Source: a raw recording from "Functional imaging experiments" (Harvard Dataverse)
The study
Two-photon imaging of one mushroom body output neuron type (MBON03, MBON04 or MBON22) in each of 27 tethered Drosophila, single- or group-housed (inferred from file labels), in five 5-minute trials: alone, before, during, and 1 h and 2 h after a second fly enters the arena.

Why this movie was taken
It is the alone trial, the within-fly control, 10 min after mounting. The head-fixed adult female, labelled "iso" (inferred single-housed), is on an air-supported ball; walking is not shown. There is no timed stimulus. MBON22 (MBON-calyx) neurites express GCaMP6s and tdTomato. Three panels show one field: top, GCaMP6s (green, calcium); middle, GCaMP6s dF/F, black (0 or less) through purple and orange to pale yellow (1.5 or more), F0 being each pixel's 20th percentile, with dim pixels damped; bottom, tdTomato (magenta, calcium-insensitive). Single plane, 0.386 µm/pixel, orientation unknown; 300 frames, 1.00 s apart, 0 to 300.6 s from scan start, each a mean of 8 raw frames. Rigidly aligned and smoothed; exposed edges are filled by reflection. Focal drift, deformation and bleaching are uncorrected, so changes shared with tdTomato may not be calcium. The authors excluded the first minute because laser-scanning onset appeared to affect fluorescence.

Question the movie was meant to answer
Does calcium in MBON22 neurites change over 5 min while the fly is alone, and if so when, where, and independently of tdTomato?

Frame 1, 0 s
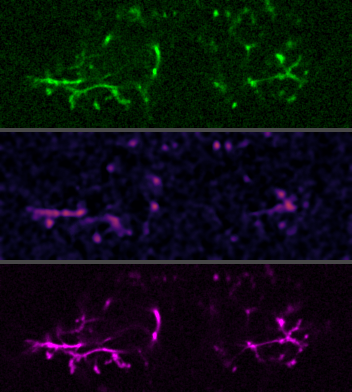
MBON22 is an atypical mushroom body output neuron, one per hemisphere, whose dendrites lie in the main calyx, with further branches in the posterior pedunculus and ventral lateral horn (PMC4273437). In the calyx, projection neurons bring odour signals to Kenyon cells, which also form synapses there (PMC7909955). Larval calyx output neurons receive many synapses from Kenyon cell dendrites and the inhibitory APL neuron but few from projection neurons (PMC10225628), so MBON22 probably follows the state of the local circuit in a similar way. Synaptic input depolarises its neurites, calcium enters through voltage-gated channels and perhaps receptors, and GCaMP6s brightens, then fades over a second or more. With one-second averages, the movie can show slow changes in calcium but not single spikes. This trial asks how much that calcium varies without another fly present.

The optical section cuts two groups of branches, so gaps between segments need not be real breaks. They may be parts of one arbor or belong to the two hemispheres; the orientation is unknown.

GCaMP6s in the neurites appears moderately above its low reference level, but unevenly: dF/F is raised along the long straight branch, part of the arched neurite and the opposite branch point, while the bright upright neurite shows only two small spots. tdTomato fills most of the same branches, which confirms the anatomy but cannot yet exclude focal drift. Scanning onset may also contribute, so I would not call this spontaneous activity yet.

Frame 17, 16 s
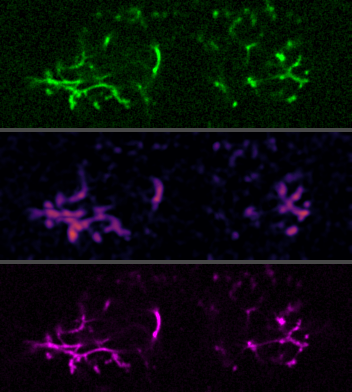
MBON22 GCaMP6s dips and then recovers in both groups of branches, probably mostly because laser scanning has just begun, before a second change that looks partly like a shift of the imaged plane. By 3 s, dF/F falls along the long straight branch, the arched neurite and the opposite branch point. It then climbs together in all three by about 8 s, while tdTomato keeps much the same pattern. A common increase in synaptic drive could do this, but three of this fly's four other trials open with the same dip and a climb within about ten seconds, so I would attribute it to scanning onset: perhaps a visual response to the laser or an effect on the indicator.

Between 13 and 16 s the pattern changes: the long branch weakens, while the upper side branch, the twigs near the junction and the upright neurite strengthen. tdTomato changes too, showing the side branch more clearly and the upright neurite as one continuous segment. The section has therefore probably moved slightly through the arbor, so I would not read this redistribution as calcium spreading between branches. GCaMP6s also gains about a tenth relative to tdTomato in both groups by 16 s, so a small real calcium increase may lie beneath it.

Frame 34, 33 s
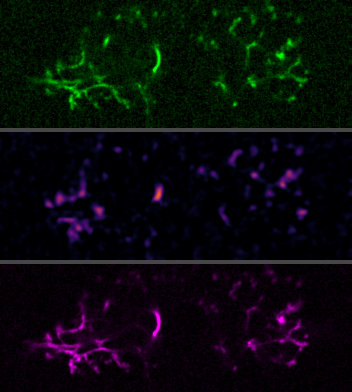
The section drifts slowly through the MBON22 arbor, and beneath this drift calcium probably declines a little in both groups of branches. dF/F falls along the long straight branch and arched neurite between 19 and 30 s, but tdTomato in the long branch also weakens by about a fifth, so much of that loss is the branch moving partly out of section. From about 22 s the upright neurite's signal concentrates in its lower part, and the upper side branch, a junction twig and the upper cluster of the opposite group stand out, the side branch and lower upright neurite more strongly in tdTomato too. I would therefore not read these local gains as branch-specific activity. Around 26 to 28 s the section slips back briefly, and the long branch reappears in tdTomato.

The best calcium candidate is a brief dip at 30 s. GCaMP6s drops by about a tenth relative to tdTomato in both groups at once, then partly recovers within a second or two. Less excitation from Kenyon cells would lower calcium this way, as would more inhibition, perhaps from the GABAergic APL neuron, which innervates the calyx (PMC8741211). Settling after scanning onset remains possible.

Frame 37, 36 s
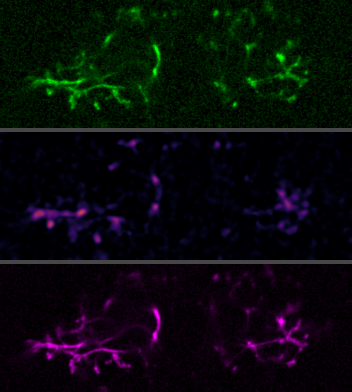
The brain has probably moved relative to the focal plane, so the section now cuts a different depth of the MBON22 arbor; I see no clear change in calcium itself. From 33 to 35 s the dF/F pattern only flickers. Within the next second the side branch and junction twigs drop out, while the outer part of the long straight branch and the opposite branch point reappear. tdTomato, which does not sense calcium, switches with them: the side branch dims, the long branch strengthens and the opposite branch becomes more continuous. Muscle contraction or haemolymph pumping could shift the brain this fast, but that is a guess.

tdTomato also reveals more of a fine process arching toward the upright neurite, suggesting that it may join the neighbouring branches.

Across each whole group, GCaMP6s relative to tdTomato stays within a few per cent through the jump. The long branch returns to almost its earlier dF/F simply by coming back into section, which confirms that the drift accounted for most of its fade.

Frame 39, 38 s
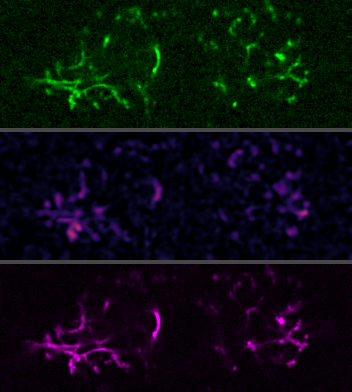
The brain has probably settled back toward its earlier depth, so the section again cuts the MBON22 branches it crossed before the 36 s shift. By 37 s dF/F falls along the outer long branch and rises in the side branch and junction twigs, while the upright neurite turns from two spots into one continuous segment. tdTomato follows much of this: the side branch sharpens by 38 s, and the fine process arching toward the upright neurite fades. A displacement that largely reverses within about two seconds suits a brief movement of the fly better than steady drift, though the cause is a guess.

In the opposite group, the link between the inner node and the branch point almost disappears in GCaMP6s at 38 s. Its tdTomato weakens by the same proportion, about a quarter, so this thin link is leaving the section rather than losing calcium; the brighter tdTomato signal simply stays visible longer. The faint dF/F rise at 38 s also covers areas without neurites, so I would not call it MBON22 activity.

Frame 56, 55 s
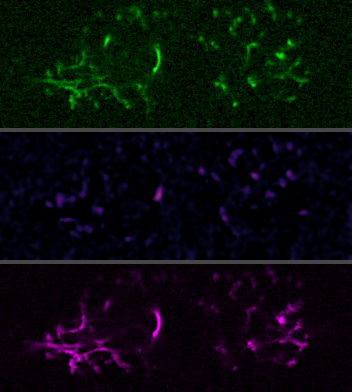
MBON22 calcium probably wavers and then rises to a brief peak at 52 to 53 s before dropping sharply by 55 s, in both groups of branches. A small peak near 45 s gives way to a dip at 48 s, about a fifth lower, while tdTomato hardly changes. By 52 s the long branch, the twigs below the junction, the side branch and the opposite branch point all strengthen, and three seconds later most of that signal is gone. GCaMP6s loses about a third relative to tdTomato within two seconds, while tdTomato keeps nearly the same outlines and dims by only about a twentieth, so focus alone explains this drop poorly, unlike the switch at 36 s. This is the clearest candidate for a calcium change so far.

The speed fits GCaMP6s decaying after excitation stops. Falling Kenyon cell drive or APL inhibition could be responsible, but neither is visible here. The shared timing suggests common input or voltage spreading through one arbor.

The fall is not uniform: the lower upright neurite keeps raised dF/F, and several isolated spots hardly dim. The long branch loses some tdTomato as the lower upright neurite gains it, so a small focal shift contributes, and this is still within the excluded first minute.

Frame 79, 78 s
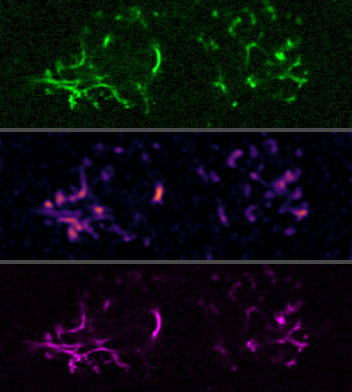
MBON22 calcium probably rises, sags and rises again, reaching a broad peak at 78 s in both groups of branches. From 55 to 63 s dF/F climbs in the side branch, the twigs below the junction, the lower upright neurite and the opposite cluster, with a short dip at 62 s. At 68 s a brief movement swaps the section toward the long branch, so part of the weakening there is focus, although GCaMP6s relative to tdTomato also sags a little. It then strengthens through 74 s; by 78 s the long branch, arched neurite and opposite branch point join in. Since 55 s GCaMP6s has gained about half relative to tdTomato, whose outlines are similar and, if anything, slightly dimmer, so a focal shift explains this poorly. This supports the calcium reading of the 52 to 55 s fall, and the later rise lies outside the excluded first minute.

Waxing and waning Kenyon cell drive, or changing APL inhibition, could produce this, but both are guesses. The shared timing again favours common input or one electrically coupled arbor. The hottest spots need not hold the most calcium: several lie on branches that earlier left the section, which could lower their F0 and exaggerate dF/F.

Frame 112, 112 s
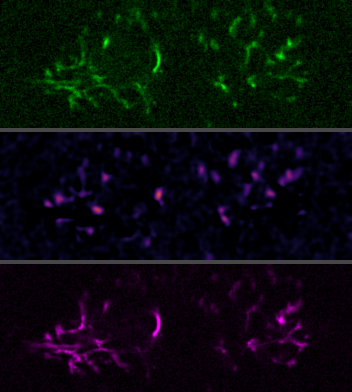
MBON22 calcium probably holds its broad plateau until about 103 s and then declines in both groups of branches. Before that, most of the change is position. The long straight branch and arched neurite lose dF/F between 84 and 95 s as their tdTomato fades too, by about a third in the long branch by 103 s, while their GCaMP6s relative to tdTomato stays level or rises slightly. The side branch and upper opposite cluster gain tdTomato over the same period and become hottest at about 95 to 103 s. The section is therefore drifting slowly from one set of branches to another, so this staggered pattern is not evidence of local input.

The fall from 103 to 112 s is different. GCaMP6s drops by about 30 per cent relative to tdTomato in one group and 20 per cent in the other, and dF/F fades in the side branch, junction twigs and lower upright neurite although tdTomato still outlines them clearly. Bleaching should not accelerate this way. A decline over some nine seconds outlasts typical GCaMP6s decay, which suggests gradually weakening drive, perhaps from Kenyon cells, rather than one abrupt stop.

The few opposite spots that strengthen by 107 s probably reflect the continuing drift.

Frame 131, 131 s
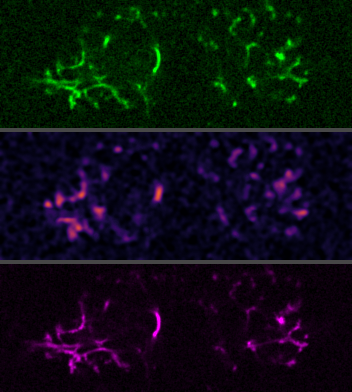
MBON22 calcium probably stops falling and builds again in both groups of branches. GCaMP6s recovers slightly by 120 s, dips from 121 to 123 s, then climbs through 125 and 128 s in the side branch, the twigs around the junction, the upright neurite and, more modestly, the opposite branch point. By 131 s the twigs below the junction and the opposite branch point are higher still, and GCaMP6s has gained about 45 per cent relative to tdTomato in one group and 25 per cent in the other since 112 s. Renewed Kenyon cell drive or relief from APL inhibition could cause this, but neither is visible.

Position adds to some of the gains. The section drifts part of the way back, so tdTomato strengthens by about a third at the opposite branch point and somewhat along the long branch, while it weakens a little in the side branch. The side branch's rise is therefore the better evidence of calcium.

The last step is less certain. At 131 s dF/F also rises faintly in areas without neurites, and tdTomato shows the same faint offset, so some of the gain, including the weak signal along the arched neurite, is probably not calcium. A few isolated spots in the opposite group weaken, which fits a slight depth change better than local inhibition.

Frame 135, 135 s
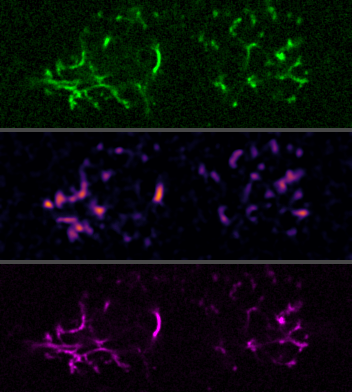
The brain probably makes another brief movement in depth, and MBON22 calcium shows no clear lasting change. At 133 s dF/F appears along the long straight branch and arched neurite and spreads through the upright neurite, while the side branch and junction twigs weaken. The opposite inner node and branch point also join more continuously in GCaMP6s and tdTomato. Within a second the pattern reverses. This repeats the 36 to 38 s sequence in milder form, so a recurring movement by the fly, perhaps muscular, seems likelier than calcium travelling between branches.

The side branch, junction twig and lower upright neurite are hottest at 134 s and ease by 135 s. A real calcium pulse could contribute, but these are the depth-sensitive sites, so I would not claim one.

By 135 s the faint dF/F outside neurites has gone, along with most of the arched neurite's signal, supporting a general offset at 131 s. The remaining raised signal suggests that part of the earlier calcium increase persists.

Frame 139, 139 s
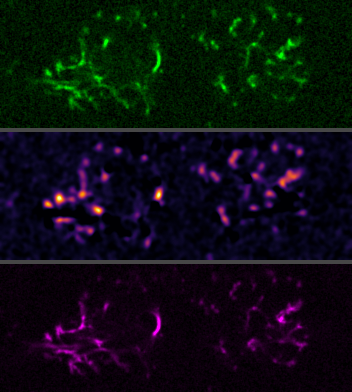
The brain has probably shifted in depth again, so the section is moving from one set of MBON22 branches to another, and a common calcium change is hard to support. After a small dip at 136 s, dF/F climbs through 138 and 139 s in the side branch, junction twig, lower upright neurite and upper opposite cluster. Meanwhile the long straight branch, the twigs below the junction and the opposite branch point weaken, with parts falling below their low reference level. tdTomato follows much of this: the long branch and opposite branch point fade, and the upper opposite cluster changes from a compact spot to an elongated segment. The change takes two to three seconds, slower than the 36 s jump, which suggests a postural or slow muscular movement, though that is a guess.

The lower upright neurite brightens in GCaMP6s without a matching tdTomato gain, so some calcium rise there is possible. However, faint dF/F also returns outside neurites, so a general offset probably inflates the gains.

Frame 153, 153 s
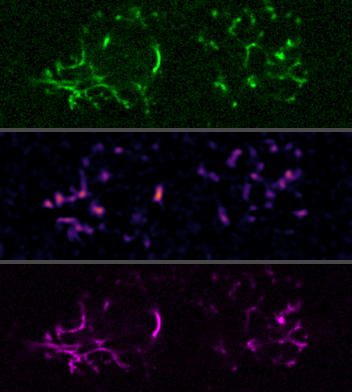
The brain has probably shifted in depth again around 146 s, returning the section toward the MBON22 branches it was leaving at 139 s. The pattern barely changes until 144 s. By 146 s tdTomato shows the opposite branch point and its link to the inner node more continuously, and the upper opposite cluster is compact again. An isolated lower process also appears in GCaMP6s and remains through 153 s. Much of the gain in the long branch is lost again by 150 s, so only part of this shift lasts.

MBON22 calcium may then rise slightly and fall. dF/F drops in both groups at 146 s, recovers to a peak at 149 to 150 s in the lower upright neurite, side branch and upper opposite cluster, and weakens by 153 s. Most of the drop and recovery in the side branch and upper cluster follows their tdTomato. A smaller part does not: GCaMP6s gains about a tenth relative to tdTomato by 150 s and loses it by 152 s, in both groups. tdTomato stays bright in the upright neurite as its dF/F falls, which favours some calcium decline. Elsewhere I would not separate calcium from small, repeated depth changes.

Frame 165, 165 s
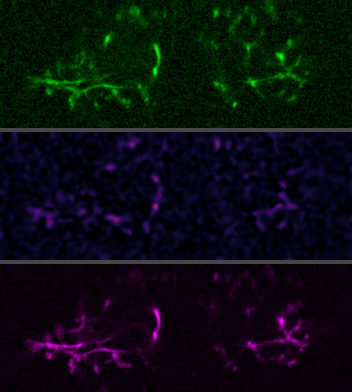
MBON22 calcium probably begins to fall after a peak near 157 s, and between 164 and 165 s the brain jumps in depth, so the section now cuts the branches seen briefly at 36 s. At the jump the side branch, junction spots and upper opposite cluster lose their high dF/F together, while the long straight branch and the opposite link and branch point return. tdTomato makes the same switch, and the upright neurite again shows two bright spots. This switch is position, not a sudden collapse of calcium. The jump undoes in about a second a drift that had slowly carried the long branch out of section since early in the trial.

The calcium fall lies on either side of it. Before the jump, dF/F stays high in the side branch and lower upright neurite, but GCaMP6s already drops relative to tdTomato, most clearly along the long branch, the twigs below the junction and the opposite branch point. Afterwards the long branch and branch point are bright in tdTomato yet still low in GCaMP6s. Waning Kenyon cell drive or APL inhibition could cause this, but neither is visible.

Faint dF/F outside neurites makes the weak signal at 165 s poor evidence of activity. The switch also strengthens the warning at 78 s: much of the sustained high dF/F may reflect branches being in section, not high calcium.

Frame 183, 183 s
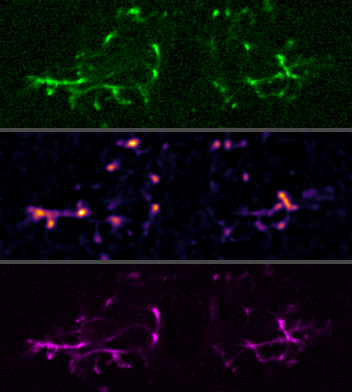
MBON22 calcium probably keeps falling slowly to a trough at 172 to 174 s and then rises in both groups of branches, although further depth shifts accompany the onset. The long straight branch brightens slightly at 168 s but sinks again by 171 to 174 s, while tdTomato mostly keeps its outlines apart from a brief movement at 173 s. GCaMP6s relative to tdTomato drops by about another tenth or more after the jump at 165 s, so the low calcium is not only a matter of position.

By 177 s dF/F jumps along the long branch, the opposite branch point and several isolated spots. tdTomato changes too: the upright neurite thins between two bright spots, the fine process arching toward it is clearer, and the upper opposite cluster lengthens into the branch point. The brain has therefore probably moved again, exposing branches rarely in section, whose low F0 would exaggerate dF/F.

From 180 to 183 s these branches strengthen together while tdTomato holds its outlines without matching gain, and signal outside neurites stays low. Since the trough, GCaMP6s has gained roughly 40 per cent relative to tdTomato in both groups, which favours a shared calcium rise, perhaps from renewed Kenyon cell drive.

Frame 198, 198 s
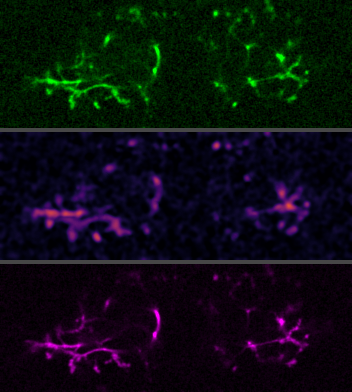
MBON22 calcium probably dips briefly at 185 s, then stays raised and climbs to a peak at 198 s in both groups of branches. dF/F drops by 185 s along the long straight branch and at the opposite branch point, then mostly returns by 188 s. GCaMP6s loses about 15 per cent relative to tdTomato in both groups within that second, while tdTomato keeps nearly the same pattern, so briefly weaker Kenyon cell drive could explain it. A short movement follows at 186 s, matching the one at 173 s, and confuses the recovery.

Between 195 and 198 s the brain also moves in depth again. tdTomato regains the side branch, shows the upright neurite as one segment and makes the upper opposite cluster compact again. The arched neurite and junction twigs gain dF/F while the isolated spots lose it, largely following this new section. Yet GCaMP6s gains about a tenth relative to tdTomato across both groups, including the long branch, which itself loses a little tdTomato. A shared calcium rise therefore probably accompanies the shift. Faint signal outside neurites, also present in tdTomato, inflates the dF/F gains.

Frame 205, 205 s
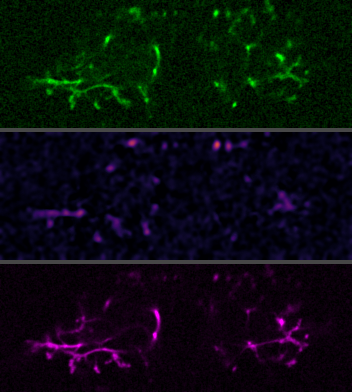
MBON22 calcium probably falls in both groups of branches from 198 to 201 s, then stays lower through 205 s. dF/F fades progressively in the long straight branch, arched neurite, upright neurite and opposite branch point, while tdTomato still outlines all of them with little loss of brightness. GCaMP6s loses about a quarter relative to tdTomato in one group and a fifth in the other by 203 s. By 205 s the link from the opposite inner node to the branch point has nearly vanished in GCaMP6s but remains visible in tdTomato. Its loss is only slightly greater than that of the branches around it, so the thin, dim link probably shares the general fall rather than losing calcium separately. A decline over about three seconds fits GCaMP6s decaying after excitation weakens; reduced Kenyon cell drive or APL inhibition could cause it, but neither is visible.

A small depth shift probably follows by 203 s. Isolated upper spots regain dF/F, the upright neurite's signal shrinks to its two ends, and tdTomato shows the fine arching process slightly more clearly. I would therefore not read the spots as local activation. The long branch keeps some raised dF/F, so calcium there may not have fallen fully to its low reference level.

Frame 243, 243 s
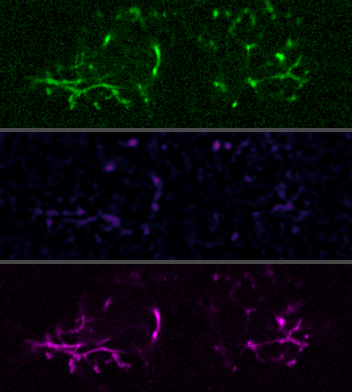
MBON22 calcium probably falls further by about 210 s, stays in a trough for some ten seconds, rises in a step and then a slower climb in both groups of branches, and drops by 243 s. A brief movement at 208 s exposes the long branch, but once the section returns, GCaMP6s relative to tdTomato is clearly lower than at 205 s and stays so to 219 s. Most of the recovery comes between 219 and 222 s, too fast for steadily building drive alone. dF/F then strengthens in the long straight branch, opposite branch point and isolated spots through 224 and 230 s. By 237 s the arched neurite, the twigs below the junction and the whole upright neurite have joined, and six seconds later most of this has faded, largely by 241 s.

GCaMP6s gains about 60 per cent relative to tdTomato in one group and 50 per cent in the other from trough to peak, while total tdTomato stays nearly steady and the sections at 214 and 237 s match closely. Signal outside neurites is lowest during the climb, so neither a jump in depth nor a general offset explains it well. This is the strongest candidate yet for a shared calcium change, well outside the excluded first minute.

Returning Kenyon cell drive, then its loss or APL inhibition, could produce this, but both are guesses. The isolated spots weaken at 237 s as the arched neurite gains, so a small depth shift may exaggerate that apparent spread.

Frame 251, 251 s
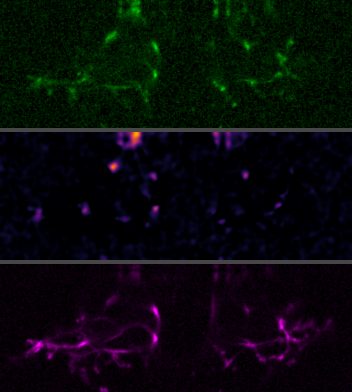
MBON22 calcium probably keeps falling toward its low reference level through 248 s, and then the brain makes a large, brief movement. dF/F lingers along the long straight branch, arched neurite and upright neurite until about 246 s, then nearly disappears in both groups. tdTomato keeps the same outlines through 248 s, so loss of excitation explains this tail of the decline better than focus does. GCaMP6s is still dropping relative to tdTomato at 249 s, so 248 s need not be the end of the fall.

By 250 to 251 s the section cuts other neurites. In tdTomato the arched neurite and twigs fragment, new opposite branches appear, and the fine arching process now runs to the upright neurite, supporting the connection suggested at 36 s. A strong postural or muscular movement could do this, but that is a guess.

I would not read the hot spots as activation: they lie where neurites newly enter the section, and the streaked signal at the upper edge is probably reflected fill. GCaMP6s stays dim along branches bright in tdTomato, so calcium may still be low.

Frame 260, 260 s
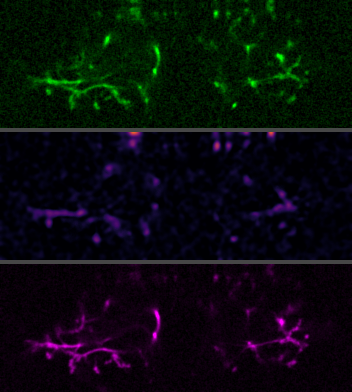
MBON22 calcium probably stays low until about 255 s, then rises in both groups of branches by 259 to 260 s. The brain largely moves back in depth by 253 s: tdTomato again shows the arched neurite and its twigs as continuous branches. dF/F nevertheless stays near its low reference level along them through 254 s, supporting the earlier reading that calcium had fallen before the 250 s movement.

At 257 s the section partly repeats the 251 s view, with hot spots in similar places, so I would not read those as activation. By 259 s tdTomato resembles its 253 to 255 s pattern without matching gain, yet dF/F is clearly raised along the long straight branch, outer arched neurite and opposite branch point. Similar sections with different GCaMP6s make a shared calcium rise likely, perhaps from renewed Kenyon cell drive.

Its closeness to the movement hints that behaviour and MBON22 activity could be linked, but one coincidence cannot show this. Residual displacement and a faint offset outside neurites at 260 s leave the size uncertain.

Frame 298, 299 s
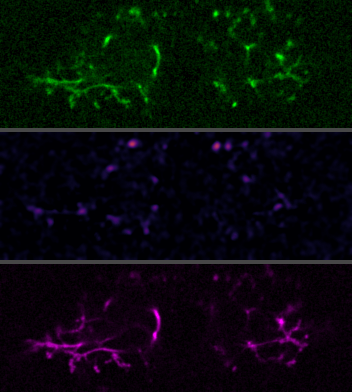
MBON22 calcium probably rises to a peak near 272 s and then waxes and wanes, peaking again near 281 and 290 s before falling in both groups of branches to a low level by 299 s. dF/F strengthens along the long straight branch, outer arched neurite and opposite branch point by 272 s, while tdTomato keeps nearly the same outlines. This supports the rise inferred at 260 s. These branches then dim by 277 s, recover by 281 s, dim again by 284 s and recover by 290 s. GCaMP6s swings by about a fifth relative to tdTomato each time, together in both groups, while tdTomato brightness stays almost flat. Repeated bursts of Kenyon cell drive, or rhythmic APL inhibition, about eight to nine seconds apart could do this, but three peaks are too few to call it a rhythm.

A small depth shift mixes with this: by 286 s isolated spots fade as weak dF/F spreads along the arched and upright neurites. By 299 s tdTomato again resembles its 273 s pattern, yet dF/F is much lower on most branches, so lower calcium is likely. The thin opposite link nearly vanishes in GCaMP6s, but it has also lost tdTomato and has not fallen more than its neighbours.

The alone trial thus supports shared calcium changes over seconds to tens of seconds. Waning Kenyon cell drive or APL inhibition could end this one, but neither is visible, and independent branch activity remains unproven.

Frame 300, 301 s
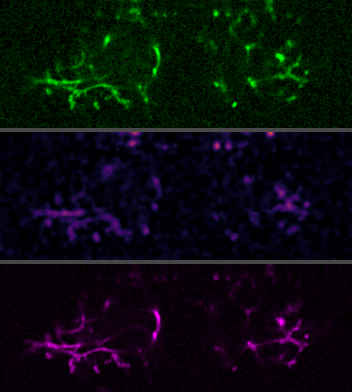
MBON22 calcium probably rises quickly in both groups of branches as the recording ends. At 300 s dF/F strengthens along the long straight branch and at the opposite branch point. By 301 s weaker signal joins along the arched neurite, the twigs below the junction and the upper part of the upright neurite. In two seconds GCaMP6s gains about a quarter relative to tdTomato in one group and a fifth in the other, while tdTomato brightens by only about a twentieth, so a focal shift explains this poorly. Renewed Kenyon cell drive could raise calcium this way, but that is a guess.

The spread between branches is less secure. A small movement brings the long branch more fully into section at 300 s, faint dF/F also rises outside neurites at 301 s, and the isolated upper process becomes more compact in both GCaMP6s and tdTomato. I would not read the new hot spots at the upper edge as activation, since the edge is filled by reflection.

The size and speed resemble the recoveries after the dips at 277 and 284 s. The low level at 299 s may therefore have been another brief trough, but no later frames can show it.

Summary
MBON22 probably pools Kenyon cell signals in the calyx, as larval calyx output neurons do (PMC10225628). Depolarisation admits calcium, which GCaMP6s reports over a second or more. Here MBON22 calcium probably wavered in both groups of branches together. The opening dip and climb probably reflect scanning onset, since three of this fly's other trials begin the same way. Calcium fell from 53 to 55 s, rose to a plateau lasting from 78 to 103 s, fell by 112 s, recovered by 131 s, and fell again from 157 to about 173 s. It rose to a peak at 198 s, lay in a trough from 210 to 219 s, stepped up and climbed to 237 s, and fell to its lowest around 250 to 255 s. From 272 s it peaked three times, about eight to nine seconds apart, and was low at 299 s before a last quick rise. Changing Kenyon cell drive or APL inhibition could produce this, but neither is visible.

The brain also moved. The section drifted slowly away from the long straight branch until 164 s, then jumped back in about a second. Brief movements came at 36, 68, 133, 173, 186, 208 and 251 s. tdTomato changed with them, so much of the strong local dF/F, such as that at 103 and 139 s, reflects position as well as calcium.

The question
The movie answers this largely. MBON22 calcium very probably changes while the fly is alone. GCaMP6s relative to tdTomato rises by 50 to 60 per cent from the 210 to 219 s trough to 237 s, and by about 50 to 80 per cent from 255 to 272 s, in closely matching sections with steady tdTomato. The two groups follow almost the same time course throughout (correlation about 0.93 once slow trends are removed), and the changes persist when those predicted from the tdTomato pattern are taken out.

Sizes remain uncertain because tdTomato bleaches, mostly in the first minute, and depth shifts and a background offset shared by both channels overlap these changes. Most apparent differences between branches follow tdTomato. The movie does not establish independent activity in single branches, a cause, or any link to behaviour.

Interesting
1. The brain seems to return to recurring depths. The sections at 0, 205 and 301 s match, as do those at 36 and 165 s, 139 and 163 s, and 173 and 186 s. Posture or muscle contraction could cause the fast switches, and slow settling of the preparation the drift. I am fairly sure of the movement, not its cause. Fast volumetric imaging with video of the legs, proboscis and abdomen could test it.

2. MBON22 calcium rises by 259 s, soon after the 251 s movement, which might mean that behavioural state influences it. My confidence is very low: calcium went on falling after the 165 s jump, and 17 clear movements across this fly's five trials show no consistent rise. Video aligned to many movement bouts, with Kenyon cells or APL silenced, could test this.

3. Calcium peaks near 272, 281 and 290 s, with dips between them in both groups while tdTomato stays steady. This could be bursting input or a slow exchange between Kenyon cells and APL, or chance. I am fairly sure of the swings but not that they are rhythmic. Longer recordings of MBON22 with Kenyon cells or APL imaged in a second colour could tell.

